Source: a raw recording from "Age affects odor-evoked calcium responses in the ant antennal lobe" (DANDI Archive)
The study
The authors image the antennal lobe of living clonal raider ants (Ooceraea biroi) during odour stimulation, to ask whether odour coding differs between young, nurse-like adults (about two weeks) and older, forager-like adults (about two months). Stimuli are five general odorants, two alarm pheromones or paraffin oil solvent; odorants are given at 3% or 48% v/v in paraffin oil.

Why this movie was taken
It is one of many recordings in that collection, not chosen for what it shows. A 15-day-old clonal line B worker (ie1-DsRed, ObirOrco-QF2, 15xQUAS-GCaMP6s) gets 3% 4-methyl-3-heptanol, an alarm pheromone, triggered from 2.4 to 7.4 s. GCaMP6s reports calcium in Orco-positive olfactory sensory axons in the glomeruli. Right antennal lobe, two-photon; up is lateral, right anterior, though the picture may be rotated or mirrored. Top row: mean of 4 planes, 25-70 µm deep; bottom row: mean of 4 planes, 85-130 µm. Left: fluorescence, contrast set separately per row. Right: dF/F against the first 3 volumes (dark grey no change, brighter a rise, black a fall). 40 volumes, 1.21 s apart, 0 to 47.18 s; pixel 0.385 µm. Only 8 of 33 planes are used, so other glomeruli are missed. Planes are aligned in x and y only; depth shifts can give flicker or lobe-wide mottling, and bleaching slow dimming.

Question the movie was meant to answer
Does calcium in the glomeruli change around the odour, and if so where, when and for how long?

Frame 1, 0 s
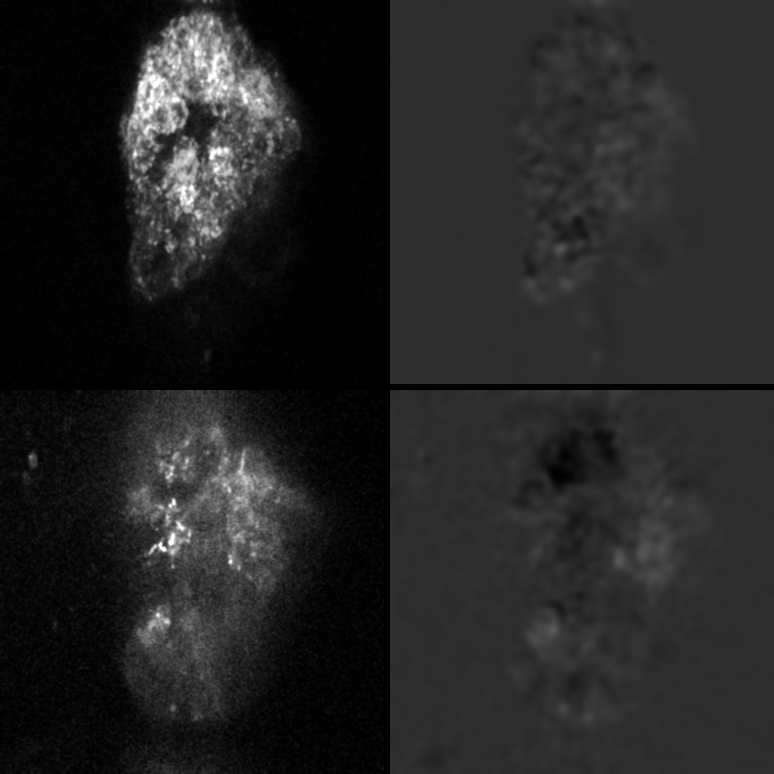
Olfactory sensory neurons in the antenna send their axons into this antennal lobe, where axons sharing a receptor generally converge on the same glomerulus and synapse onto projection neurons and local interneurons. In most ant sensory neurons, an odorant receptor pairs with Orco to form a cation channel. Odour opens it, the neuron fires, and calcium enters the axon terminals to drive transmitter release. GCaMP6s reports that calcium only in Orco-positive axons, so postsynaptic cells stay invisible. Ants have hundreds of glomeruli, and the test is which of those sampled here respond to 4-methyl-3-heptanol.

The odour has not been triggered, so the lobe is at rest. Axon terminals densely fill the superficial glomeruli, packed around a dim core that probably holds little labelled neuropil. Deeper down, sparser bright strands look like axon bundles or coarse terminals among fainter glomeruli. The deep medial end is a dim compartment about 45 µm across, far wider than the 10-17 µm of ring-shaped superficial glomeruli; I call it the large medial glomerulus, but it may hold several. Resting brightness mixes reporter amount, axon density and basal calcium, so bright glomeruli need not be active.

In the deep planes, one lateral cluster sits below baseline while an anterior patch and the terminals at the posterior edge of the large medial glomerulus sit slightly above it. Because this volume is part of its own baseline, these differences probably reflect spontaneous calcium fluctuation or a depth shift, not an odour response.

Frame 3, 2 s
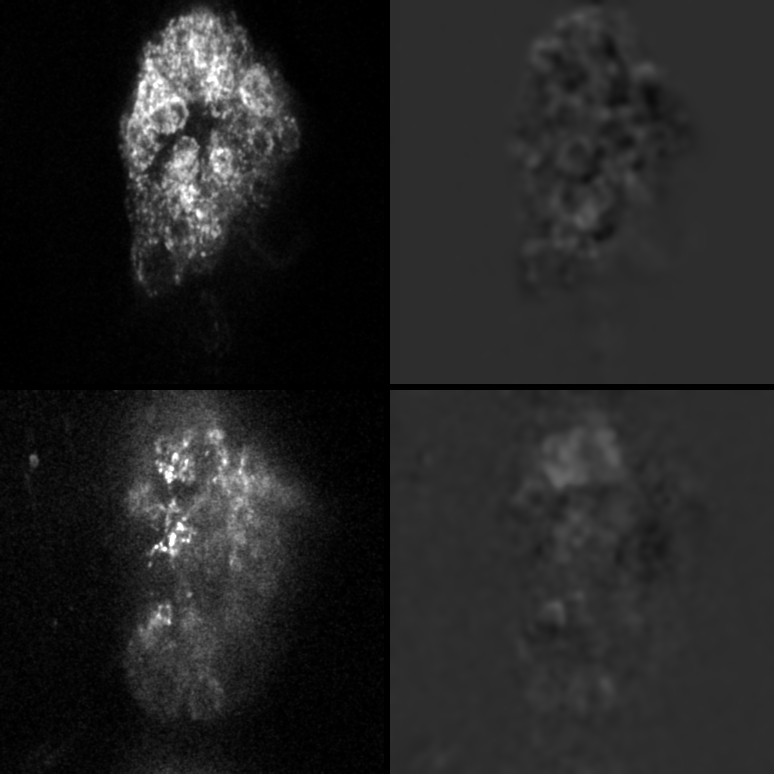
The lobe is still effectively at rest: this volume falls at the odour trigger, and the pheromone still has to travel to the antenna, enter the sensilla and open receptor-Orco channels. The deep lateral cluster climbs from below baseline through near zero at 1 s to modestly above it, with its coarse terminals brighter, while the deep anterior patch goes from above baseline to below. The lateral rise began before the trigger, so it is unlikely to be evoked.

Tissue movement in depth is the likelier cause. Superficial glomeruli now show sharper rims, and the most medial one looks hollow, as if the planes cut them at another level. Axon terminals often cluster toward a glomerulus's rim in insects, so a small shift changes how much labelled neuropil is sampled. Spontaneous firing in the lateral axons could contribute. Because all three volumes form the baseline, an odour response must exceed these swings and persist.

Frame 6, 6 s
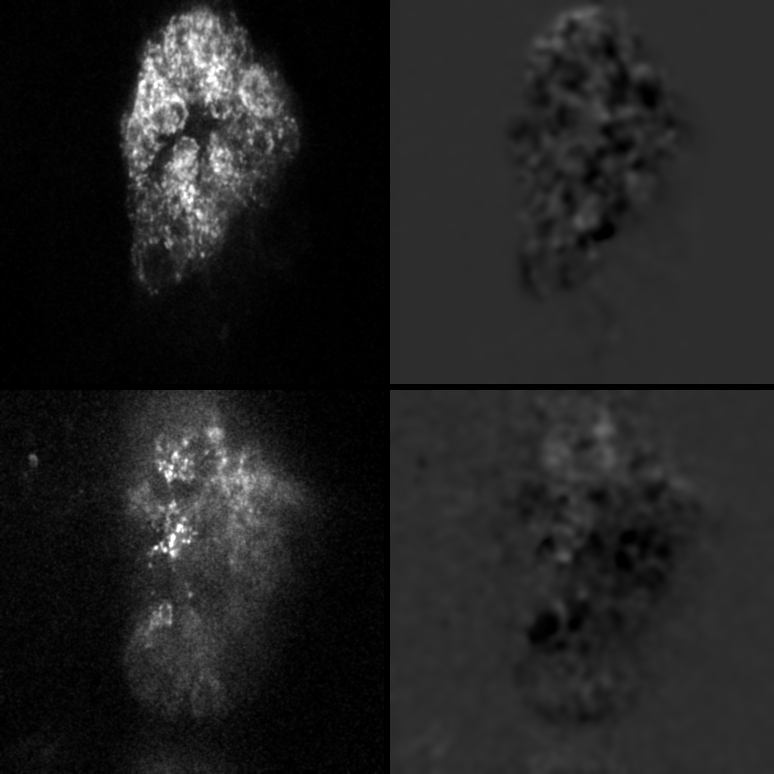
About 4 s after the trigger, no sampled glomerulus shows a convincing pheromone-evoked calcium rise. The deep lateral cluster returns to near baseline at 4 s, then is modestly and unevenly above it at 5 and 6 s, no stronger than its swing at the trigger. A weak response there remains possible.

The clearer trend is a fall. The deep anterior neuropil drops progressively below baseline, and the axon terminals at the posterior edge of the large medial glomerulus stay below it, lowest at 6 s. Odour can suppress sensory axons, by inhibiting the receptor or through GABA from local interneurons, but a depth shift fits better. At 5 s a bright crescent borders the medial loss, as if the terminals were displaced, and the deep anterior strands blur. Superficially, rises and falls intermingle within glomeruli, and one central glomerulus loses its sharp rim.

Silence so far need not mean no response. The odour still has to reach the antenna after the trigger, and in this ant's other recording with the same odour the deep medial neuropil is also still at baseline at this time. Responsive axons could also lie in unsampled planes.

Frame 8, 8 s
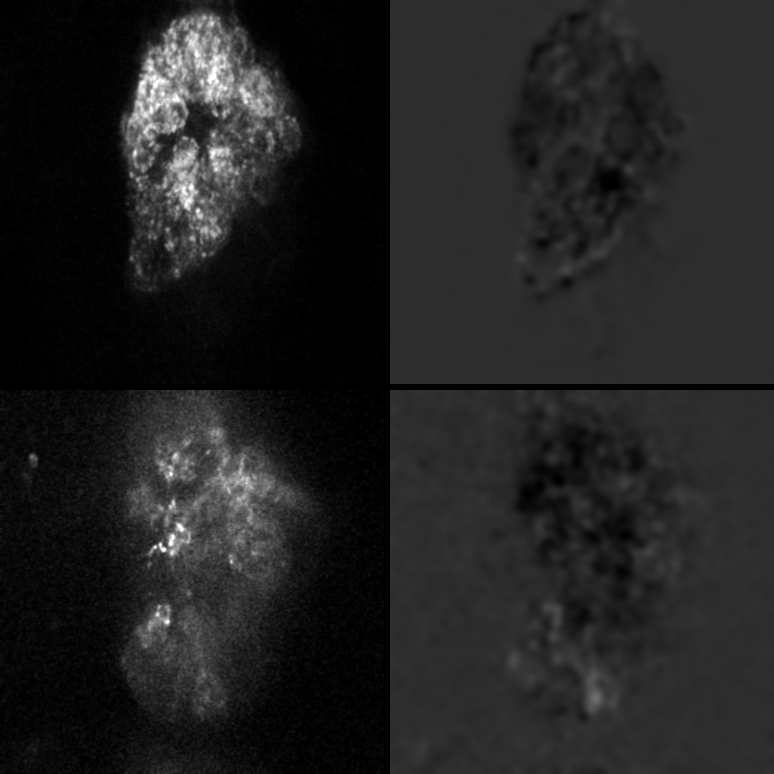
As the odour trigger ends, sensory axons at the anterior edge of the large medial glomerulus, or in a small neighbour overlapping it, brighten in what is probably the start of a pheromone response. They go from baseline at 6 s to about 30% above it at 7 s and stay about 20% above at 8 s. Calcium entry through pheromone-driven firing would do this. The axon texture and glomerular border sharpen too, so a depth shift may contribute. The onset, 4 to 5 s after the trigger, is slow for receptor-Orco channels, but odour delivery could account for the delay. This ant's other recording with the same odour shows a rise at the matching place in the same volume, as do two other young ants at a similar place; its propionic acid recording does not.

The weak lateral response left open earlier now looks unlikely: that deep cluster falls below baseline at 7 s, before the trigger ends, and further at 8 s. Sustained suppression also loses support. The posterior terminals of the medial glomerulus go from a strong loss, through a paired bright crescent and loss, to near baseline, while the deep anterior neuropil largely recovers. Superficially, the fall becomes widespread at 8 s with a thin bright line along the medial border, as expected if tissue moved.

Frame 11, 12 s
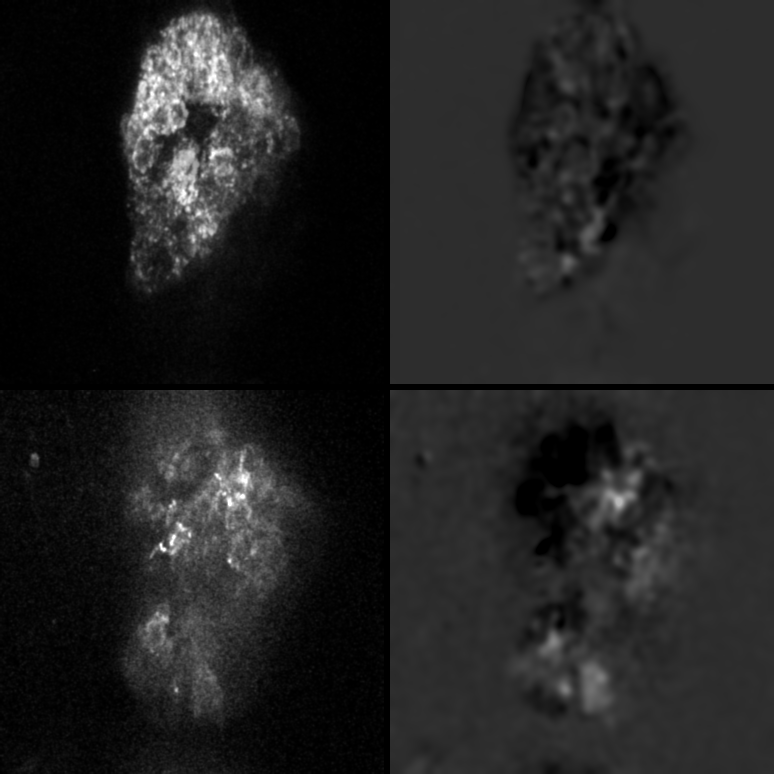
The medial axons keep their calcium signal after the odour ends, while much of the deep lobe shifts around them. At the anterior edge of the large medial glomerulus the rise is about 18% at 10 s, when most deep neuropil is below baseline, then about 30% at 11 s and 43% at 12 s. The patch broadens and changes shape at 12 s, so displacement probably adds to it. Even so, an ongoing response is likely, because this ant's second recording with the same odour also climbs here over the same seconds and the propionic acid recording does not.

Coarse terminals in the lateral cluster fade steadily from 10 s and have almost vanished by 12 s, which fits tissue moving in depth. The medial glomerulus agrees: its posterior terminals fall, then reappear at 12 s slightly displaced as a ring with paired loss and gain. The superficial lobe develops a similar pair along its medial border.

Strands just anterior to the lateral cluster emerge at 11 s and stand out sharply at 12 s, about 15% above baseline. Their pattern changes abruptly at 12 s, so the planes probably cut different axons there, but calcium entry could contribute.

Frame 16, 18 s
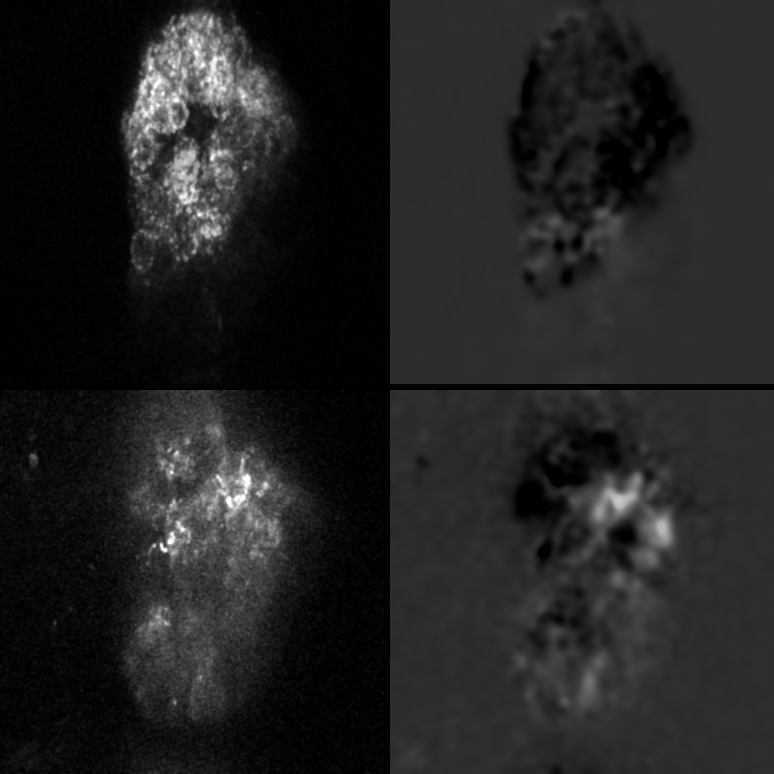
The axons at the anterior edge of the large medial glomerulus stay above baseline for the whole 6 s after 12 s, as a lasting pheromone response would. The broad patch narrows to a streak at 15 s, when its rise falls to about 19%, then recovers to about 30% by 18 s. The changing outline shows that tissue still moves there, but the gain is not lost between volumes.

The lateral terminals reappear at 13 s, though still below baseline, while the strands anterior to them stay above baseline throughout, climbing from about 10% at 13 s to nearly 30% at 18 s. These strands may be a second, later response: they also rise in this ant's other recording with the same odour, from 13 s. The evidence is weaker than for the medial patch, because the strands brighten briefly with propionic acid too and here sharpen at 18 s as the lateral loss deepens. A new anterior rise at 17–18 s borders a persistent loss, suggesting displaced neuropil.

Superficially, the anterior margin dims at 15 s, partly recovers at 16 s and dims strongly by 18 s, while the lobe's medial tip fades and its end glomerulus becomes a compact ring. Such reversible, margin-wide changes suggest a shifted sampling depth.

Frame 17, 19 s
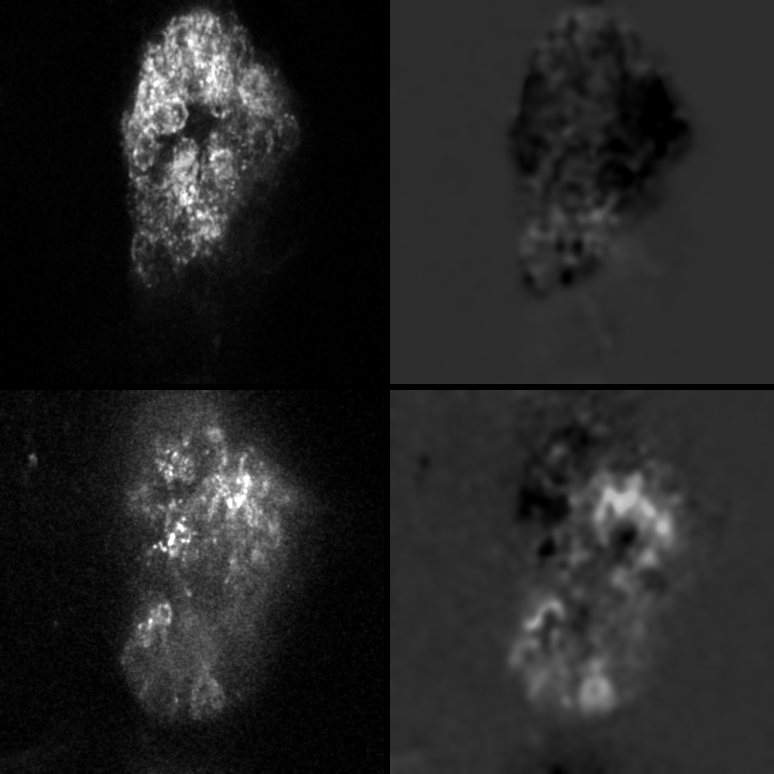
The lobe's medial end brightens abruptly 12 s after the odour trigger ended, a jump too sudden and too late to be a simple response to 4-methyl-3-heptanol, but it comes on top of a rise already present there. At the anterior edge of the large medial glomerulus the patch doubles from about 30% to 66% above baseline and changes from a streak into a compact round glomerulus with a slightly dimmer centre. That outline favours the small-neighbour reading. Axon terminals at the posterior edge rise from mottled near-baseline signal into a thin hooked rim within the same volume. Calcium entry could brighten these terminals, but the new border and the simultaneous posterior change suggest that the planes have moved to cut both rims, exaggerating the continuing anterior signal.

The lateral loss shrinks over the same interval, while the strands anterior to it stay bright and nearly join the anterior rise, wrapping around the persistent loss. Sustained calcium in those strands remains possible. Superficially, the anterior margin stays low and the medial-end glomerulus loses its closed ring, so the sampled depth probably shifted across the lobe.

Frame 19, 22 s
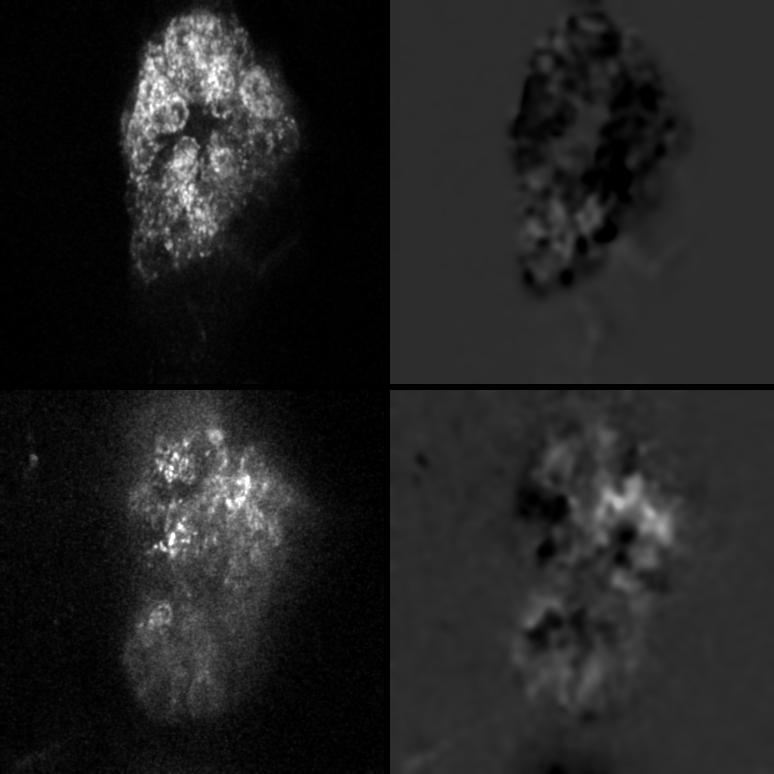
The medial-end jump at 19 s proves transient, as axon terminals moving through the sampled planes would produce, but the anterior-edge rise beneath it has not ended. The round glomerulus there loses its outline by 21 s and is only diffuse streaks at 22 s, yet those axons are still about 30% and then 20% above baseline, close to their level before the jump. A slowly ending pheromone response plus a brief depth shift fits this best. At the posterior edge, the hooked rim of terminals holds through 21 s, then fades at 22 s as a loss opens beside it, the paired change expected from displacement.

The strands anterior to the lateral cluster stay above baseline, but at 21 s two compact patches brighten in and beside them, and by 22 s the pattern resembles 19 s again. Persistent calcium there remains possible on top of the shift. Laterally, the cluster remains dim at 21 s, then rises slightly above baseline while the loss posterior and medial to it remains. Superficially, the anterior margin partly recovers and a ring-shaped glomerulus sharpens there, as expected from a changed depth.

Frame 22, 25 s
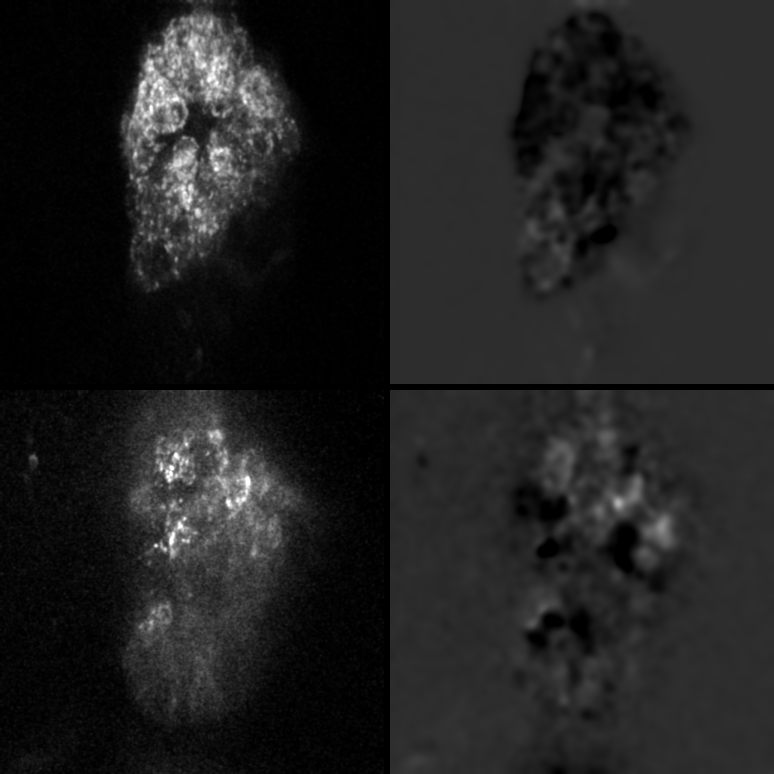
The medial axons that brightened at 7 s fade toward baseline 16 to 17 s after the odour trigger ended, as a pheromone response would when firing stops. The anterior edge of the large medial glomerulus drops from about 20% above baseline at 22 s to 3% at 25 s. In this ant's other recording with the same odour the rise there lasts longer, and slow dimming of the whole lobe here, about 14% by now, will hide the end of a weak signal.

The clearest other change is a back-and-forth shift. The deep strands anterior to the lateral cluster form a nearly continuous rise at 22 s, split into two patches around a larger loss at 23 s, nearly rejoin at 24 s as their outlines blur, and split again at 25 s as they sharpen. Alternating patterns with changing focus fit axons rocking in and out of the sampled planes, perhaps from respiration, pulsation or muscle movement. Beneath the alternation, the strands beside the lateral cluster decline gradually from about 30% to 12%, so slowly falling calcium is also possible.

The posterior medial loss keeps a thin bright rim and a second loss deepens beside it, as displaced terminals would produce. Superficially, the anterior margin's dimming lasts through 24 s, then eases abruptly at 25 s as the medial-end glomerulus regains its ring, again favouring altered depth.

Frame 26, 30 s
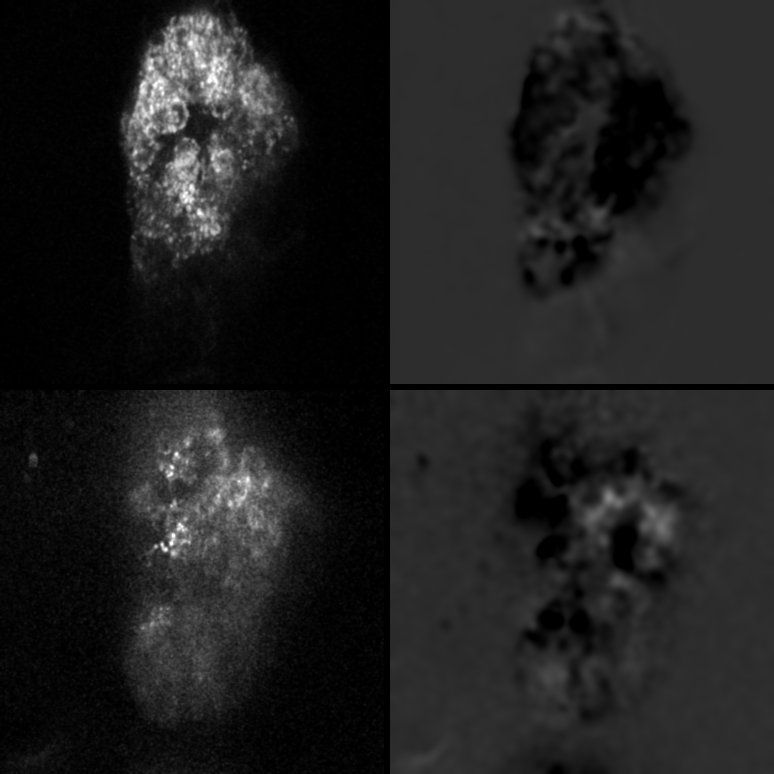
About 19 to 23 s after the odour trigger ended, the medial pheromone candidate hovers just above baseline and is below it by 30 s, while other sensory axons come and go as the tissue moves. In the large medial glomerulus, the posterior terminals brighten into the hooked rim seen at 19 s, peaking at 28 s, but almost all of that gain is gone by 29 s. The same anatomical outline returning for about one volume fits recurring tissue motion better than firing, although decay speed alone cannot decide it: purified GCaMP6s loses half its signal in about 0.8 s at 20 °C (PMC5138832), less than one volume.

The lateral cluster broadens its rise at 27 s, weakens at 28 s and falls below baseline by 29–30 s as its coarse terminals fade. Beaded axons just medial to it barely change over the same seconds, so uniform dimming cannot explain the loss.

The two anterior patches brighten with the medial rim at 28 s, then blur and nearly rejoin by 30 s; sustained calcium there remains unproven. Superficially, the anterior glomeruli dim strongly from 28 s and the medial-end ring dissolves, consistent with another depth shift.

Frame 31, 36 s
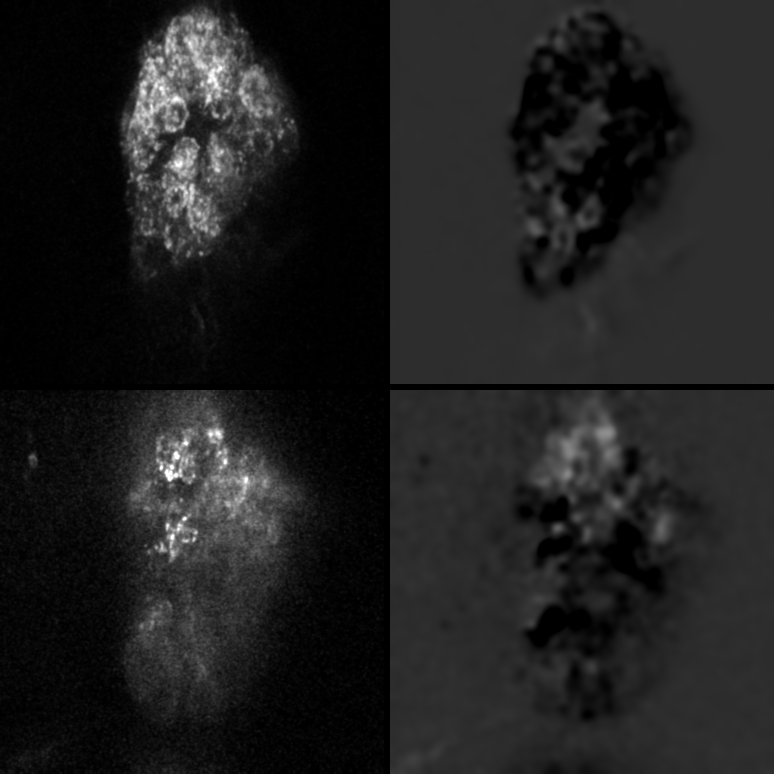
The lobe's strongest lateral rise appears about 29 s after the odour trigger ended, too late and too unsteady for a simple pheromone response. The deep lateral cluster moves from below baseline to modestly above it at 31 s, stays there until 34 s, nearly loses the gain at 35 s, then brightens broadly at 36 s as its coarse terminals stand out as a ring. A spontaneous calcium burst could brighten these axons within one volume. At the same moment, however, superficial glomeruli sharpen into rings and fine fibres appear beyond the lobe's medial end, so a depth shift probably contributes much of it.

The anterior strands decline: their broad rise breaks up at 31 s, leaving a compact patch that weakens to a streak by 35–36 s. This fits either axons leaving the planes or slowly falling calcium. The large medial glomerulus keeps its posterior loss, and its anterior-edge candidate does not return.

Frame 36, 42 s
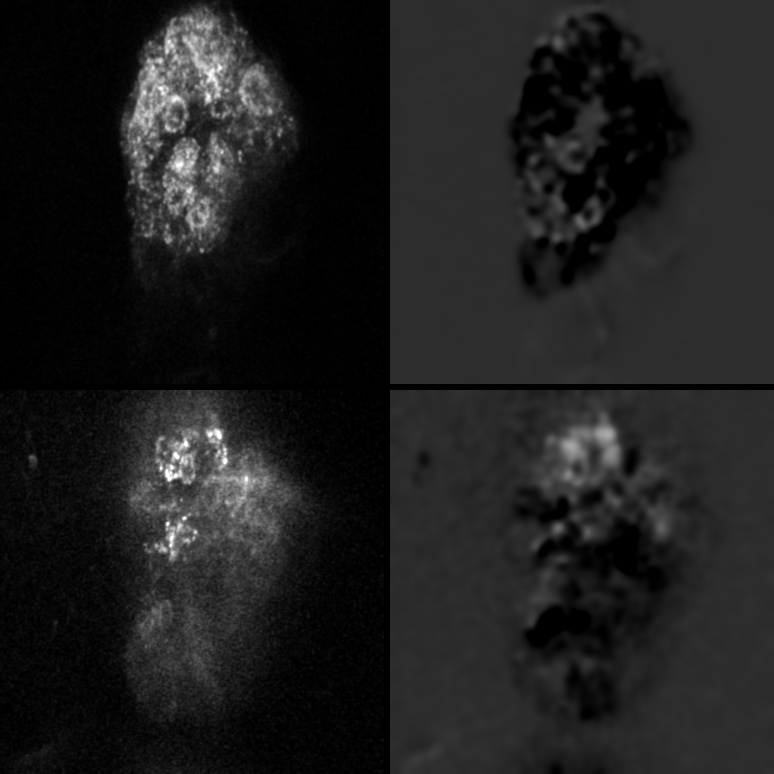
Axon terminals at opposite ends of the deep lobe now alternate almost volume by volume, about 32 to 35 s after the odour trigger ended, which fits rocking tissue better than firing. At 39 and 41 s the anterior strands brighten into a long strip while the hooked rim of terminals reappears at the posterior edge of the large medial glomerulus; both largely vanish at 40 and 42 s. Two separate sets of axons rising and falling in step, with changing outlines, are more easily explained by one movement than by matched bursts of firing. Respiration or muscle movement could drive them, but at 1.21 s per volume the true rhythm may be faster.

Only the anterior strip returns. The strands close to the lateral cluster, bright since 12 s and fading by 30 s, stay at or slightly below baseline, so slowly falling calcium remains a possible reason for their decline.

The lateral cluster weakens most clearly at 41 s, then regains a strong rise at 42 s as a superficial medial-end glomerulus sharpens into a ring. Because this cluster otherwise stays above baseline, late spontaneous calcium may underlie the motion, but nothing ties it to the pheromone.

